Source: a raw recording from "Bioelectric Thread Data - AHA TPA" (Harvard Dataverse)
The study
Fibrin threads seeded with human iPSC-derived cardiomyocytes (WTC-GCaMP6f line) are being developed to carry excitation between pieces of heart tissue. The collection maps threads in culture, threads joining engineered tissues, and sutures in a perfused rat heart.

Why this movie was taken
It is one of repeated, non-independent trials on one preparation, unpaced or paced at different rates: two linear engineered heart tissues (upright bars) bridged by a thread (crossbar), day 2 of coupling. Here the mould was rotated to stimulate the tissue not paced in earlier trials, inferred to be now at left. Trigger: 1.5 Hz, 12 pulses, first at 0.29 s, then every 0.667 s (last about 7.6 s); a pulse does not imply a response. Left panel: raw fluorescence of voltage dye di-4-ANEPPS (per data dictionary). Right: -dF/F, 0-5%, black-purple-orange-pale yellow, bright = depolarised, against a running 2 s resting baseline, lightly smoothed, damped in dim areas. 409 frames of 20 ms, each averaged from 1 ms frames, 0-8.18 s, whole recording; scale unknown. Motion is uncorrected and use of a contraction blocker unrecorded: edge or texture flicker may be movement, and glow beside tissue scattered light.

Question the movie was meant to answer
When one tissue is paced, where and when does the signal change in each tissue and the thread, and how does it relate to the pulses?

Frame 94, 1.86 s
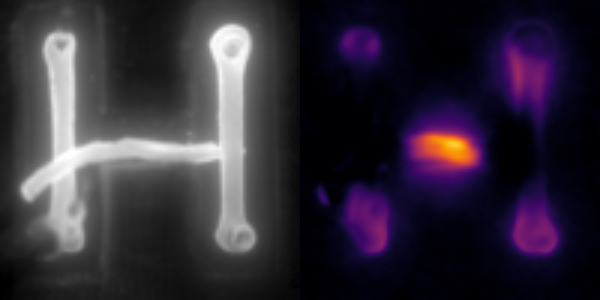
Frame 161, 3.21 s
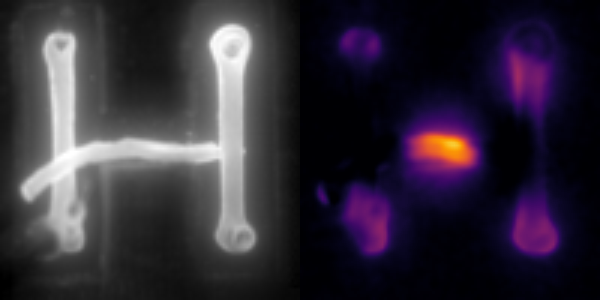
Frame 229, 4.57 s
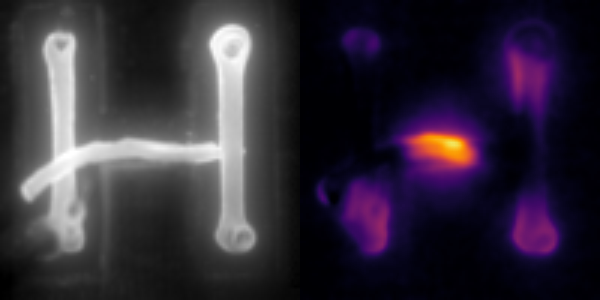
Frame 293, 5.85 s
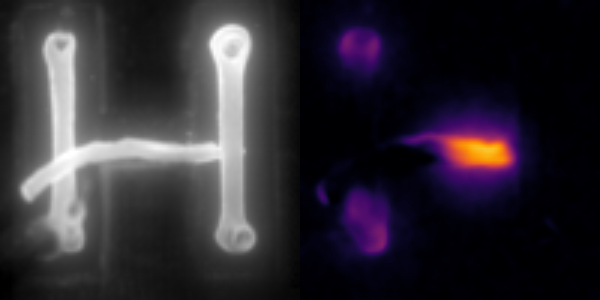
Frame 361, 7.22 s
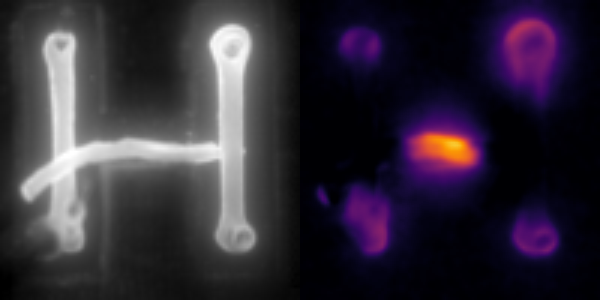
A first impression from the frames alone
Wenckebach-like failure at one thread-tissue contact, while both tissues and the rest of the thread stay excitable. Seen: the left tissue keeps its 0.67 s beat, and the thread lags further behind it over several beats (about 0.14 to 0.20 s in the notes). The thread then stays at rest on both sides of the crossing at 4.89-5.37 s, although the upper shaft fires. The next beat crosses with little lag (about 5.43-5.59 s). The right tissue misses its response at 5.59-5.85 s. Established: growing delay, a drop, then a reset is the signature of a rate-dependent weak link such as the atrioventricular node. Inference: two days after joining, the contact is an all-or-none gate with a small safety margin. A thread could then look fully coupled in short or slow tests and still act as a rate filter.

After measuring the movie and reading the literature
A heart-tissue bridge lags, skips, then resets
In four of four repeat recordings of one preparation, the signal crossed from a paced strip of heart tissue to a living thread a little later on each beat until one beat failed to cross, and the delay then reset whenever the recovery was recorded; the cause is untested.

Three tests that a mechanism needs could not be run: slower pacing in the same direction, a light control, and 1 ms timing. What follows is therefore a pattern, with its cause open.

At 1.5 Hz the paced left tissue does not miss. In movie 058 its lower end fires about 0.16 s after each pulse, the wave climbs the bar, reaches the thread crossing about 0.29 s later and goes on to the top. The thread on that bar answers later and later, from 129 to 179 ms. On the beat at 4.74 s it stays at rest on both sides of the crossing, 0.06-0.18% against 2.9-4.1%, while the visible left bar fires. The next beat crosses in 70 ms, and the right tissue misses one response. The first reader saw this correctly.

It repeats in 4 of 4 movies at this rate: six drops, each after growing delay, and five of five recorded recoveries at 36-70 ms. Thresholds and regions do not matter. The raw grey panel, free of the running baseline and colour map, gives the same sequence. Averaging to 20 ms limits timing to a few milliseconds and cannot make a beat vanish. All four movies come from one preparation.

Some measurements go against a simple reading. Tissue amplitude beside the crossing falls about 17% before the drop and recovers after it; this may be light scattered from the thread, but a weakening source is not excluded. No drop occurs at 0.5 Hz or unpaced, yet there the wave crosses from thread to tissue, so rate and direction are mixed.

Textbook Wenckebach block follows one curve linking each delay to the rest before it. Here it does not: in all seven informative second-run steps the delay is longer than the first run allows, and 059 blocks after 118 ms where it had earlier conducted after 139. The four first steps after a drop are uninformative. A slower change seems to be added. Fluorescence restarts high in every take and decays over about 3 s, so light plus dye is one candidate, but the dye paper opened blames the dye itself, not light. An after-effect of the pause or pacing memory fits as well. The first drop falls at beat seven or eight in all four, which chance would give in 3-18%, so a link to recording start is only suggestive.

The record reports only successful propagation, and no source paper was found. The nearest paper opened, PMC12477673, shows intermittent coupling with a 97 to 172 ms delay jump. New here is the repeated lag, drop and reset at a thread-tissue contact, a new case of a known kind.

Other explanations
Rivals for the slow part, which sum to about 100%:
1. Stationary recovery-dependent Wenckebach, the first reader's form. For: growing lag, reset, and first post-drop lags that fit it (4 of 4). Against: 7 of 7 informative transitions deviate the same way. About 25%; assumes a monotone curve.
2. Light and dye lower the margin. For: whole-field fluorescence restarts 1.8% high in each take and decays with tau 2.8-3.5 s, so light was lower before; PMC8222999 reports dye inhibition of sodium current. Against: that paper says its effects were not phototoxic; no light control; no drift at 0.5 Hz in 039, within about 10 ms; first drop at beat 7-8 in four takes would happen by chance in 3-18% for cycles of 8 to 4 beats, so locking to recording start is only suggestive. About 35%.
3. Pacing memory or an after-effect of the pause. For: run 2 always follows a pause. Against: thread APD50 hardly changes (stub 192-205 before, 192-198 after in 058); pacing seems already running before the first recorded pulse. About 40%.
Rivals for the observation:
4. Weakening left tissue below the crossing. For: raw Ly135 amplitude falls about 17% before the drop in 058, similarly in the others. Against: timing is regular, the wave passes on to the top, and amplitude there may include thread light. Tissue under the thread is hidden. About 7%.
5. Artefact or copied file. Against: raw-panel repeat, no repeated frames, different bleaching levels and lags between takes. Noise correlation for 057 (0.65 against a 0.31 control) was not a clean test. About 1%.

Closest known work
PMC12477673 (opened in passages) is nearest: small iPSC engineered tissues in rabbit heart couple intermittently, 2:1 to 4:1; one trace holds 97 +/- 5 ms for three beats, then 172 ms. Same: weak early coupling, variable delay, lost beats. Differs: host-graft interface, calcium signal, field effect proposed, no Wenckebach run in the passages read. Left as new: beat-by-beat lag growth, drop and reset at a thread-to-tissue contact, with a lag curve that shifts between runs.
PMC4217357 (opened in passages): review of source-sink mismatch and tissue-expansion block; same mechanism class, no engineered contact.
PMC8222999 (opened in passages): di-4-ANEPPS slows ventricular conduction and inhibits sodium current, cites transient AV block in dyed rat hearts; direct dye effect, not light.
PMC10154624 and PMC12740972 (not opened): Purkinje-ventricular delays and coupled cell pairs; leads only.
PMC11604727 (not opened): history of Luciani-Wenckebach group beating.

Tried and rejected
057 as a copy of 058: zero-lag correlation 0.997, but bleaching levels and lags differ, so treated as separate near-identical takes. Failure of capture: lower-left tissue follows every pulse in 056-058. Longer thread action potentials: little change. Running-baseline artefact: raw panel gives the same result. Random phase as explanation of the shared first-drop beat: cannot be excluded, 3-18%. Not available: 1 ms frames, stepped rates, days 4 and 7, light control, same-direction slow pacing.

